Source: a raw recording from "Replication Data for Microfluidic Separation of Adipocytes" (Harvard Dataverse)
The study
Adipocytes (fat cells) are fragile and hard to separate by size. The authors adapt deterministic lateral displacement, which uses arrays of pillars, to such large cells. The dataset holds microscopy of cells after sorting, still inside the device, plus Coulter Counter size measurements.

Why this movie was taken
It is one of three recordings, from the small-, middle- and large-cell outlets of one device at 20 mbar, made to measure cell size distributions, not to track cells. This one shows suspended cells in the parallel channels of the small-cell outlet. Species, fat depot and viability are not recorded; cells are inferred to be unfixed. Grey is transmitted light (inferred), with no marker; free lipid droplets cannot be told from cells. 4x objective, 4 µm per pixel, field 2.05 mm wide, 2 ms exposure. 225 consecutive frames, 0.1086 s apart, cover 0 to 24.3 s of a 54.2 s recording. No stimulus is recorded. Flow is undersampled: objects are inferred to move left to right by about 250-300 px per frame, so a free cell appears in only one or two frames. Objects at similar positions in successive frames are different unless stuck. Contrast is fixed; shading is uncorrected.

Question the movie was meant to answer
What sizes of cells are present in the small-cell outlet after sorting?

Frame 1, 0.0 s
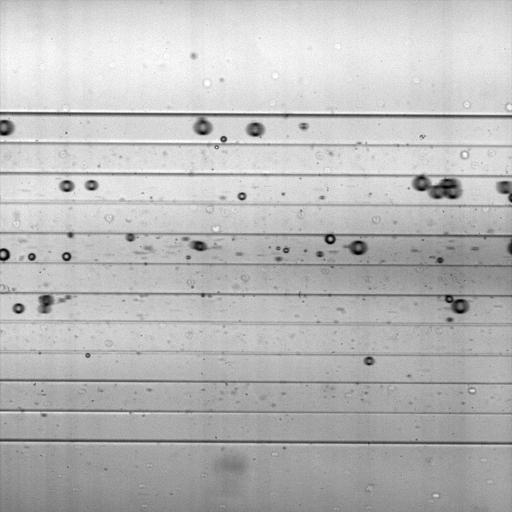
These are suspended adipocytes, each normally a single large lipid droplet wrapped in a thin rim of cytoplasm and plasma membrane. That build makes them buoyant, fragile and strongly refractile, so they act as small lenses with a dark rim and bright centre. Free oil released from a ruptured cell would look the same here. Upstream, in deterministic lateral displacement generally, particles above a critical diameter are bumped sideways by tilted pillar rows while smaller ones follow the streamlines. This movie asks which sizes reached the small-cell outlet.

Flow is already carrying a mixed population. Round bodies occupy alternate strips, which are probably the channels, separated by solid walls. They range from roughly 15-35 µm rings to bodies about 65-70 µm across, so the fraction is not uniformly small. Bodies near mid-channel are smeared along the flow, which inflates their length, whereas several rings beside the walls are crisp, as expected if liquid moves slowest there. A cluster of about four bodies and a touching pair suggest adhesion, although chance overlap is possible. The faint streaks among them could be debris, tiny droplets or stromal cells. Smooth, round outlines suggest intact cells but cannot establish viability.

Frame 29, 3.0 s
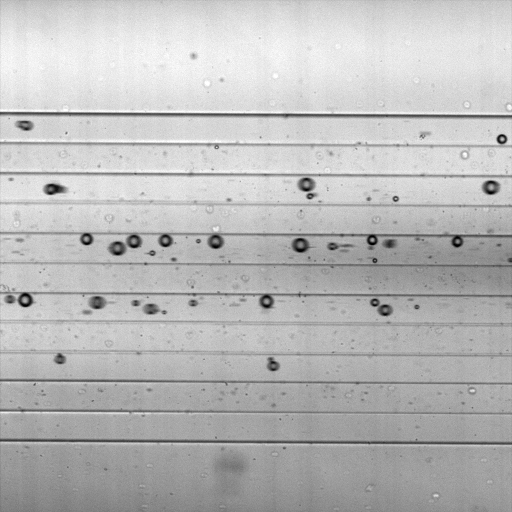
The outlet is still delivering a mixed suspension. At the stated flow a cell crosses the field in a fraction of a second, so every free body here is a new arrival rather than a cell that moved or changed size. Rings of about 20 µm still travel with bodies of about 60-65 µm, so the breadth seen at the start was not a single unusual moment.

Arrival is patchy: the lowest cell-carrying lane briefly held a train of six bodies, but now holds only two main ones, one with a smaller body touching it. Groups also recur in other lanes, and one body in the second lane now carries a dark smear on its downstream side, perhaps a small cell being passed or attached, leaked material or chance overlap. Adhering cells could travel as one larger particle.

No cell visibly lodges in a lane, so there is no sign of clogging. Some crisp rings may be buoyant cells near the channel roof, where flow is also slow, not only beside the side walls.

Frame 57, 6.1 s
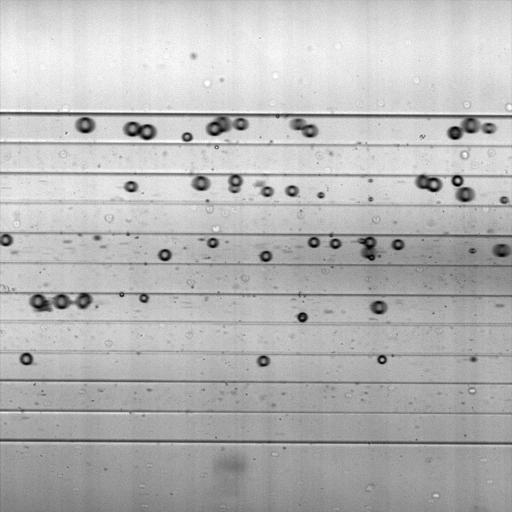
The outlet is delivering adipocytes unevenly. The uppermost lane carried no cells at about 4.5 s, a well-spaced train of nine at 4.8 s, and now about a dozen cross together, several paired or overlapping. At this flow they are new arrivals, not a change in the cells. Swings of this size are about what independently spaced cells would give by chance, so they need no clumped release upstream. The middle lanes stay busy. A sixth, outermost lane, empty of cells at first, carried a ring at about 4 s and then a close pair, so it too receives cells.

Sizes still run from about 20 to 65-70 µm. Since human adipocytes often exceed 100 µm (PMC6224185), these larger bodies may lie below the device's cutoff; squeezing of soft cells past pillars is another possibility.

Three similar bodies travel in line, two apparently bridged by a faint strand, with ragged material beside the first. That favours real adhesion here, perhaps through undigested matrix or debris from broken cells, though overlap remains possible. No cell has lodged.

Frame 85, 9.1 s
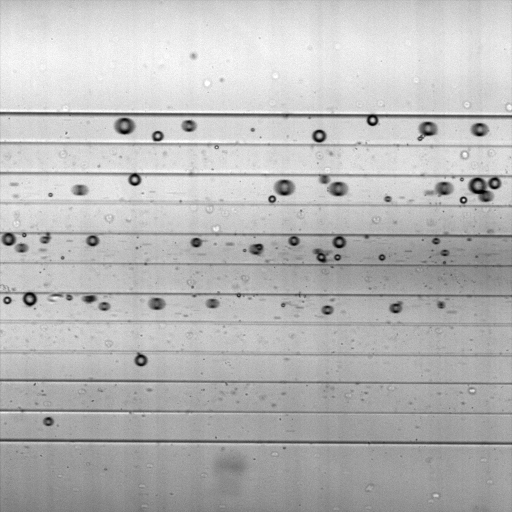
The outlet keeps releasing adipocytes unevenly. The uppermost lane has thinned from about a dozen bodies to about eight. The fifth lane carried about nine at 8.7 s and now holds one. The sixth, outermost lane receives occasional cells, mostly about 40-60 µm, with a smaller ring now, so the fraction spreads across all six.

A size bias across the lanes is clear: since 6.1 s about half of the single round bodies in the first lane measured at least 60 µm across the flow, about a third in the second, and only 12-19% in the third to fifth. This could be residual sideways displacement of larger cells, so sorting may continue within this outlet, though the overlap is wide.

At 6.2 s a fan of fine strands roughly 150 µm long streamed behind two cells in the fourth lane, probably a tuft of undigested matrix, and the bridged trio seen just before could no longer be recognised intact. The fourth lane now carries a bright, irregular sliver. Intact adipocytes are round, so these are probably matrix strands or remnants of broken cells, though no rupture is seen. No cell has lodged.

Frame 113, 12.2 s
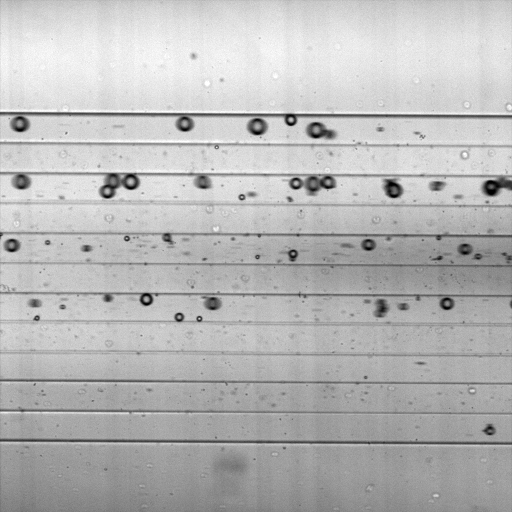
The outlet keeps passing adipocytes of mixed size, and some of its apparent clumps now look like cells passing one another. In the second lane, two groups of three each contain a smeared body beside crisper ones. Cells firmly bound together should move at nearly the same speed and smear alike, so some probably overlap at different depths in the flow, although a tumbling clump could also blur unevenly. This weakens my earlier lean toward adhesion for groups in general. Other bodies, including a large one in the top lane and a ring in the sixth, carry small appendages that may be attached cells, droplets or debris.

Delivery stays intermittent: the fifth lane received several brief trains, the largest about nine bodies at 11.5 s, and now shows only a streak. The largest bodies, near 65-70 µm, still favour the upper two lanes, where 58% and 30% of single round bodies measured at least 60 µm across, but bodies of about 60-65 µm also crossed the fourth, so any residual sorting is graded. No cell has lodged.

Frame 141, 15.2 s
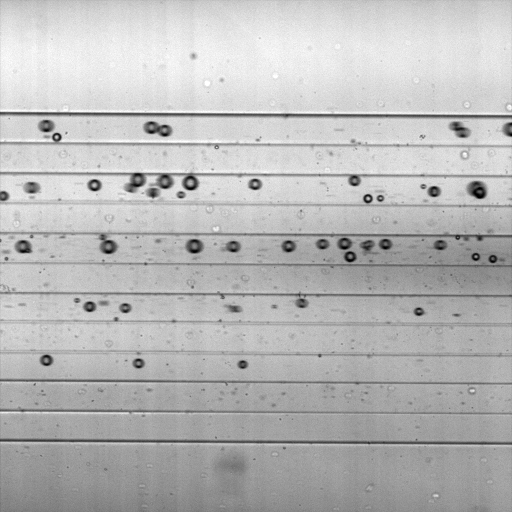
The outlet is carrying more adipocytes: about 50 bodies of 20 µm or more are now in view at once, against about 33 in the first 3 s, with no clear change in their sizes. Within lanes the number still swings quickly. The third lane carried a dense train, then mostly small bodies, and now about ten cells. Its neighbours do not surge in step, and such swings need no more than randomly spaced arrivals.

The fifth lane has received cells in nearly every frame, peaking at eight or nine around 13.2 s and now holding three of roughly 40-50 µm. Rings, mostly near 48 µm, also crossed the sixth. Bodies of 60-65 µm ride in the second and third lanes too, yet the bias remains: about half of the single bodies in the first lane reach 60 µm, a quarter in the second, and 7-14% in the third to fifth.

Fine streaks concentrate in the second to fourth lanes, while the outer lanes carry mostly clean, round bodies. Debris too small to be bumped should follow the streamlines, so those lanes may mark the undisplaced sample stream. One-way displacement alone would not readily explain mid-sized cells in the debris-poor lower lanes.

A ragged body trailing a strand passed in the second lane, resembling matrix or a damaged cell. No cell has lodged.

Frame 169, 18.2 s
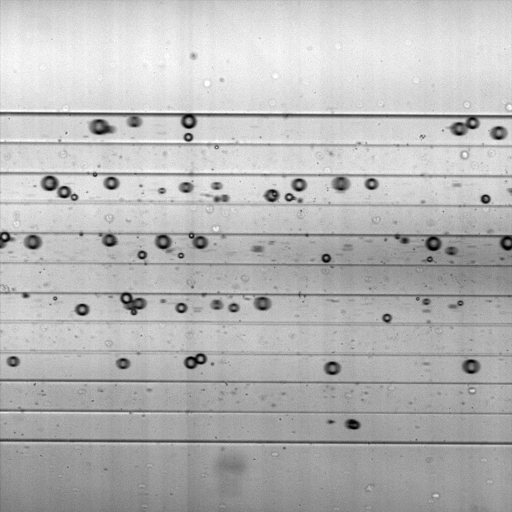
The outlet still delivers a broad mix of adipocytes, and the size bias between lanes holds despite exceptions. The fifth lane carries two bodies about 60 µm across the flow, and similar ones fill the third. Over the last three seconds, though, about 42% of single bodies in the first lane reached 60 µm, 23% in the second and only about 14-15% in the third to fifth.

A bias within lanes is also apparent. In the second to fourth lanes, roughly 80-90% of the bodies of 60 µm or more ride in the half nearer the first lane. In the second, three quarters of the 20-30 µm rings keep to the opposite half, whereas in the third and fourth small rings run near both walls. Large cells cannot centre close to a wall, but that exclusion is symmetric, so the skew may be a residue of upstream displacement.

The sixth lane received two rings, then an elongated dark body without one bright centre: an overlapping pair or a deformed cell. A wavy sliver, probably matrix fibre, crossed the fourth. No cell has lodged.

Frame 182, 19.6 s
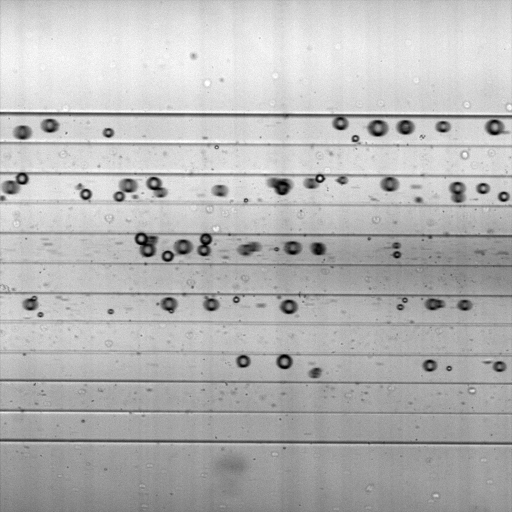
The outlet still passes a mixed adipocyte suspension, with numbers swinging lane by lane. The top lane filled with about ten bodies, thinned to as few as three, and now carries nine, while the sixth lane delivered single rings and is now empty of cells. Nothing has lodged.

The within-lane size bias persists. In the third lane some cells near 60 µm ride close to mid-channel now, while crisp rings of about 50 µm hug the wall toward the first lane. Even so, since 18.2 s about 90% of bodies of 60 µm or more in the second and fourth lanes, and about three quarters in the third, kept to the half nearer the first lane. Small rings favour the opposite half only in the second lane; in the fourth they run near both walls.

The third lane's compact group mixes crisp and smeared cells, suggesting different speeds and therefore crowding more than firm adhesion. A very dark spot in the second lane, where a crisp ring crossed a blurred body, likewise fits overlap at different depths.

Ragged bodies also crossed the fifth lane, so the outer lanes are not free of larger debris. Fine streaks nevertheless stay about five to ten times commoner in the middle lanes, which still fits an undisplaced sample stream there.

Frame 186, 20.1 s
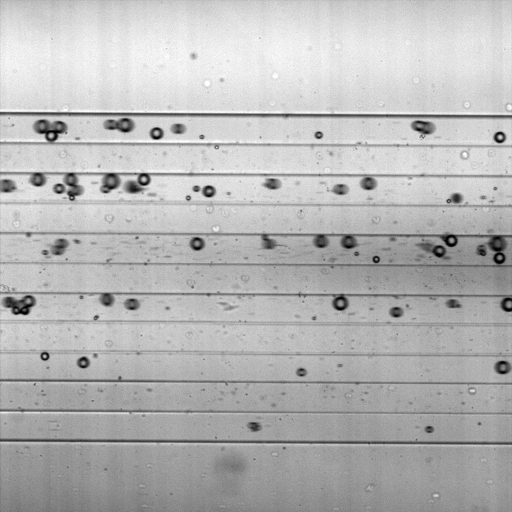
Adipocytes are travelling at different speeds within a lane, so neighbours shift against one another. In the top lane a crisp ring of about 45-50 µm near the wall began just ahead of a neighbour near 70 µm. Both advanced about 0.8 mm per frame, but the larger cell closed from about 55 to 35 µm behind the ring; the ring now remains near the exit after the larger cell has apparently left. That fits near-passing in a sheared flow, though loose attachment is not excluded for this pair. Other bodies in the same train probably moved 1.2-1.4 mm, and smaller wall-side ones 0.55-0.7 mm. The fourth lane's new cluster of crisp small rings and smeared larger bodies could have the same origin.

The sixth lane receives small bodies again. A compact dark body lacking a bright centre crossed the second lane, covering about 1.25 mm in one frame; it is perhaps a defocused adipocyte or a non-adipocyte clump. The fourth again carries slivers, probably matrix. Nothing has lodged.

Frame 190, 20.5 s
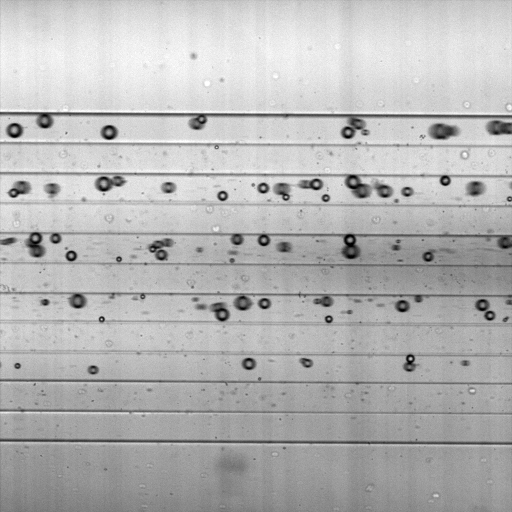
The top lane's adipocytes disperse because they travel at different speeds, which is the clearest case yet of crowding rather than adhesion. About seven bodies entered bunched together, and by the next frame that group had probably spread over more than half the lane. Matching by size and distance from the wall, a ring of about 40-45 µm near the wall advanced roughly 0.7 mm and one of about 55 µm roughly 1.15 mm, while the blurred, larger bodies went further ahead.

The trio at the top lane's entrance at 20.1 s had also separated within one frame, and the fourth lane's compact cluster did not reappear intact. Slow cells stay in view longer, so frame-by-frame counts would overweight small cells near walls.

The fifth lane stayed busy as the sixth emptied. A wedge-shaped body and a sliver, probably debris, passed in the third. Nothing has lodged.

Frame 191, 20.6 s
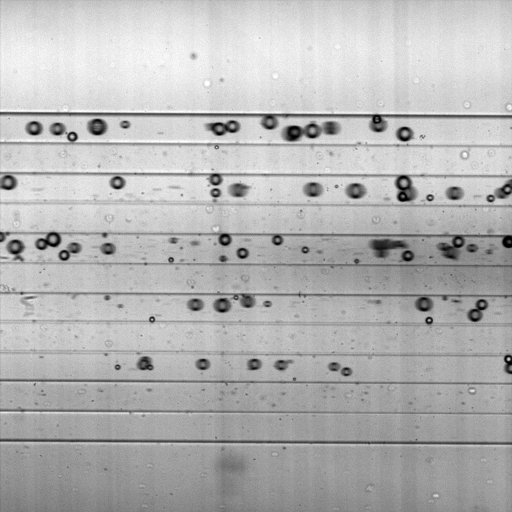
The smallest bodies are creeping along the channel boundaries while other cells race past, so cell speeds span a wider range than I gave. Matched by size and wall distance, rings of about 20-25 µm near the third and fourth lanes' lower walls advanced only about 0.2 mm, and a tinier one in the fifth about 0.14 mm. Such bodies could stay in view for ten or more frames, so counting every frame would heavily inflate the small-cell fraction.

Not every group disperses. In the fifth lane, touching cells of about 30 and 45 µm travelled about 0.4 mm together, shifting only slightly; a first-lane pair probably did likewise over 0.7 mm. This could be adhesion, or merely similar speeds.

The third lane now carries a ragged dark mass about 150 µm long, without clear bright centres: probably a clump or tissue remnant, though overlapping cells remain possible. The first lane has refilled with about a dozen bodies, and nothing has lodged.

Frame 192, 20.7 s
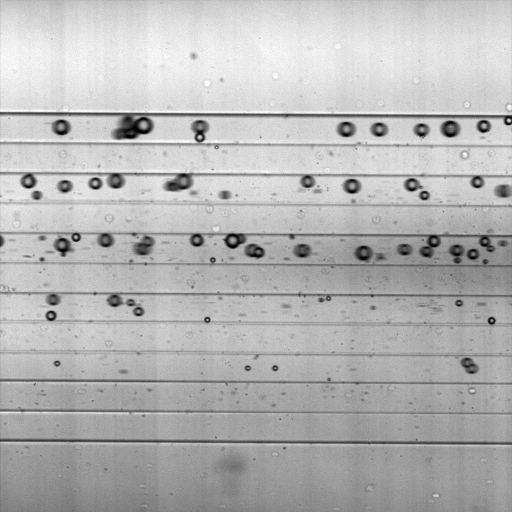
Larger adipocytes are sweeping past small ones held in slower liquid, and several apparent attachments come apart. In the fourth lane, three smeared bodies left within one frame, so even the rearmost covered about 1.3 mm, slightly above the stated range. A tiny ring that had looked tucked between two of them probably advanced only about 0.4 mm. In the fifth lane, a ring of about 25 µm overlapping a larger body likewise fell behind, moving about 0.5 mm. A ring on the first lane's upper wall probably did the same. Some small "appendages" I considered attached at 12.2 s may therefore have been cells being passed.

This sorting by speed now leaves mostly rings in the fifth lane, apart from one overlapping pair, so a single frame can misrepresent the sizes delivered.

The third lane has filled with nearly twenty bodies, and its ragged mass passed out without lodging. The first lane's new cluster mixes crisp and blurred cells, again suggesting crowding.

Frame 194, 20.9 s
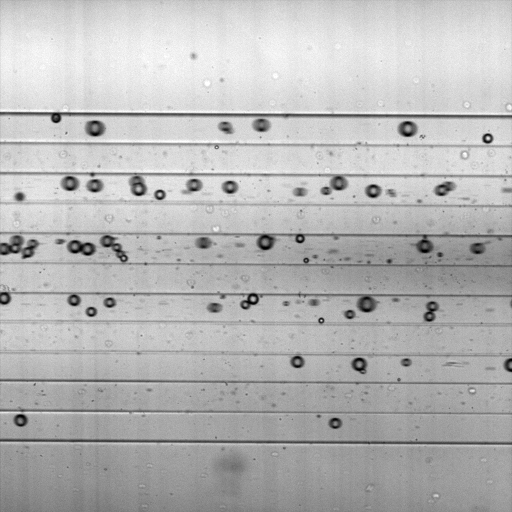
Adipocytes moving at different speeds are now making groups as well as breaking them. In the fifth lane, a lone ring of about 25 µm advanced roughly 0.6 mm while a larger cell about 0.4 mm behind it advanced about 1 mm. The two now overlap, so the small body that looks attached is probably being passed. A close pair in the fourth lane likewise probably formed from two cells that were apart one frame earlier, while a first-lane pair separated.

Rings near the walls kept steady but different speeds across two successive steps: about 0.14 mm per frame in the fifth lane and 0.19 and 0.23 mm near the lower walls of the third and fourth. This strengthens the case that wall distance and depth set their pace.

A body about 70 µm across travels in the fourth lane, so even the largest size is not confined to the upper lanes, although cells of 60 µm or more remain several times commoner in the first. The third lane's new string of shrinking cells could be adhesion or crowding. Cells of about 50 µm re-entered the sixth lane, and nothing lodged.

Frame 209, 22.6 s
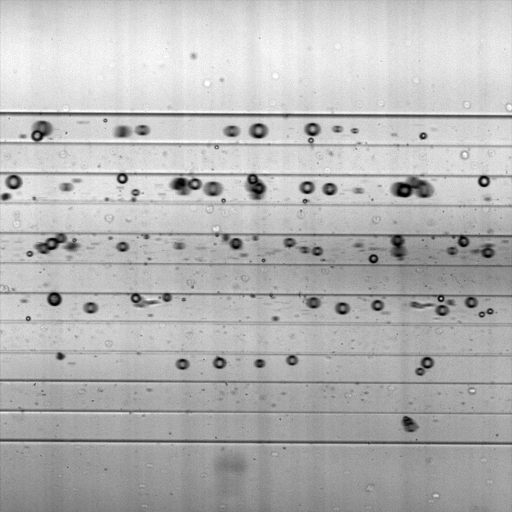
The outlet is passing nearly twice as many adipocytes at once as in the first seconds, about 59 bodies per frame, now with more tissue debris among them. The fourth lane carries two slivers, each roughly 100 µm long. One spans the gap between two rings and may be a matrix strand tethering them, though chance alignment is possible. In other displacement devices, shear aligns non-spherical particles with the flow so that they are sorted by their short axis (PMC4213443), which could explain how long fibres reach a small-cell outlet.

The sixth lane delivered occasional rings, emptied, and now holds a ragged dark body about 65-70 µm across with several tiny bright points, probably a clump of small cells or droplets, or a damaged adipocyte. A dense dark body with a trailing strand crossed the fifth lane at 22.3 s. Large ragged pieces thus reach the outer lanes, although fine streaks stay concentrated in the middle ones.

Crisp rings of about 55-65 µm now ride toward the first-lane side of the second and fourth lanes. Slow travel is therefore probably not confined to small cells, so the counting bias depends on position as well as size. A touching pair in the fifth lane covered about 1.1 mm together unchanged, as did a train behind it, so firm adhesion or equal speeds remain possible there. Nothing has lodged.

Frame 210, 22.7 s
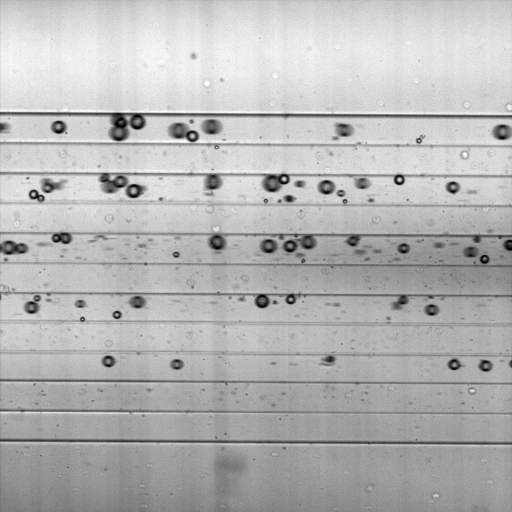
The fifth lane's adipocytes move almost as a convoy, while cells elsewhere shear apart. Three bodies of about 40-50 µm near mid-channel probably advanced 1.05-1.1 mm in order, and a dark ragged body behind them went about as far. Cells at similar positions in the flow can therefore stay together without adhesion. In the first lane, by contrast, a ring that overlapped a larger cell advanced about 0.6 mm and the larger cell probably about 1.2 mm. A crisp second-lane ring likewise fell behind the dark cluster it had overlapped.

The fourth lane's large crisp ring, about 60 µm across, covered roughly 0.8 mm, so it is slower than mid-channel cells but far faster than tiny wall-hugging rings, which again crept only about 0.15-0.2 mm.

The matrix tether I suggested at 22.6 s now looks unlikely: the first ring probably reappears without the sliver or its partner. The sixth lane's ragged body left without lodging.

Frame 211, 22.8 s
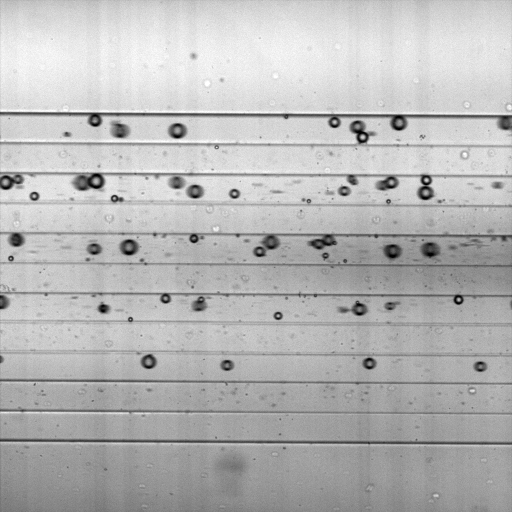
Adipocytes are swapping neighbours as faster ones pass slower ones, so most small "attached" cells here are better explained by overtaking than by adhesion. In the fourth lane, a ring of about 30 µm that touched a larger cell probably advanced 0.65 mm; its neighbour appears to have gone about twice as far, and the ring now overlaps a different, blurred cell. In the second lane, a touching pair of about 30 and 40 µm likely split, moving roughly 0.3 and 0.8 mm, with the slower one nearer the wall. The first lane's compact cluster also spread out.

Passing makes new pairs too: a second-lane cell has drawn level with a ring it probably trailed by about 0.6 mm.

Tiny wall-hugging rings kept their pace of 0.17-0.19 mm. The fifth lane's convoy is looser than I implied, since two following cells probably drifted apart, covering about 1.05 and 1.2 mm. The sixth lane carries no obvious cells, and nothing has lodged.

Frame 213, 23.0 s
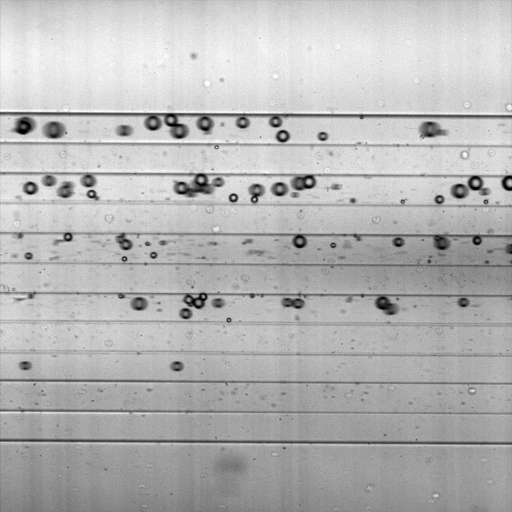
Overtaking among the adipocytes can now be followed through a complete encounter. In the third lane, a crisp ring of about 35 µm near the upper wall travelled alone, overlapped a body about 60 µm across, then was alone again as the larger one apparently left. The ring probably advanced about 0.57 mm at both steps, so it was passed without measurable drag or adhesion.

In the first lane, rings of about 55 and 40 µm beside the lower wall probably covered 0.78 and 0.80 mm, almost keeping their spacing. Their similar pace despite different diameters supports position in the flow as the main control on speed. Tiny wall-hugging rings again crept 0.17-0.23 mm.

The first lane has filled to about a dozen bodies while the third and fifth thinned. The fourth gained a tight foursome of rings about 35-50 µm across, which could reflect crowding or adhesion. The sixth lane is still empty of obvious cells, and nothing has lodged.

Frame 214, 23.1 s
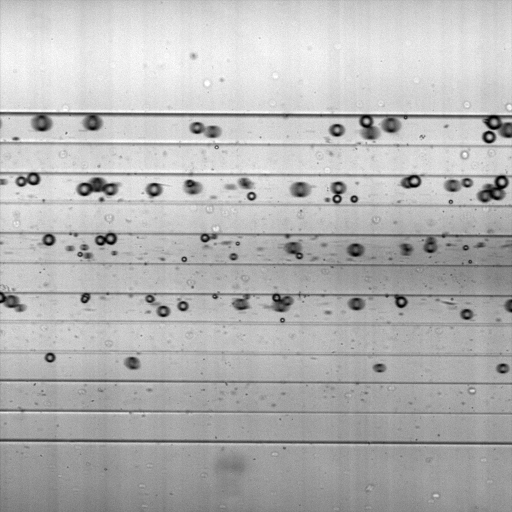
Crowded adipocytes continue to be pulled apart by their different speeds. The fourth lane's tight foursome does not reappear intact. Its wall-side ring probably advanced about 0.3 mm and now overlaps two different cells, while the ring farthest from that wall probably went about 1.1 mm. This favours crowding over the adhesion I left open at 23.0 s, although two of the four cannot be matched securely and could still be joined.

In the second lane, rings of about 35 and 30 µm beside the lower wall each covered about 0.4 mm, so cells in similar flow layers stay near each other unattached. A first-lane ring that touched a larger body covered about 0.8 mm and now overlaps another cell. Tiny wall-hugging rings again crept about 0.16-0.24 mm.

A second-lane cell carries a thin strand, probably matrix, reaching ahead of it downstream. The fifth lane has gained cells, including one near 55-60 µm. The sixth lane remains empty of obvious cells, and nothing has lodged.

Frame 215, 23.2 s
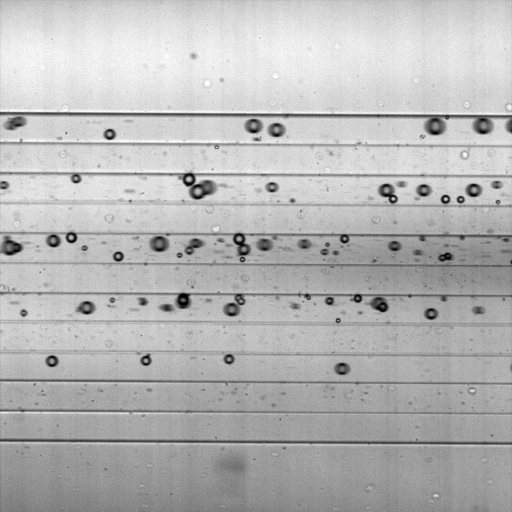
The fastest adipocytes travel further than I had allowed, and the wall-side ones keep creeping, so the lanes continue to shear apart. In the first lane, two bodies about 65-70 µm across kept nearly the same spacing and wall distance while probably advancing about 1.57 mm, beyond my earlier maximum of about 1.3 mm. Tiny rings beside the lower walls of the second to fourth lanes covered only 0.19-0.23 mm. Per-frame counts therefore underweight fast, mostly large cells even more than I implied.

In the fourth lane, the wall-side ring that overlapped two cells is alone again after another step of about 0.33 mm, confirming passing. The second lane's compact trio loosened: two members probably moved 1.2-1.26 mm and moved apart, and one now overlaps a slower ring. Two rings beside that lane's lower wall stayed close at about 0.43 mm each.

A fourth-lane pair of small rings probably moved together by 0.6 mm; adhesion remains possible. The third lane has refilled as the first thinned, the sixth still carries no obvious cells, and nothing has lodged.

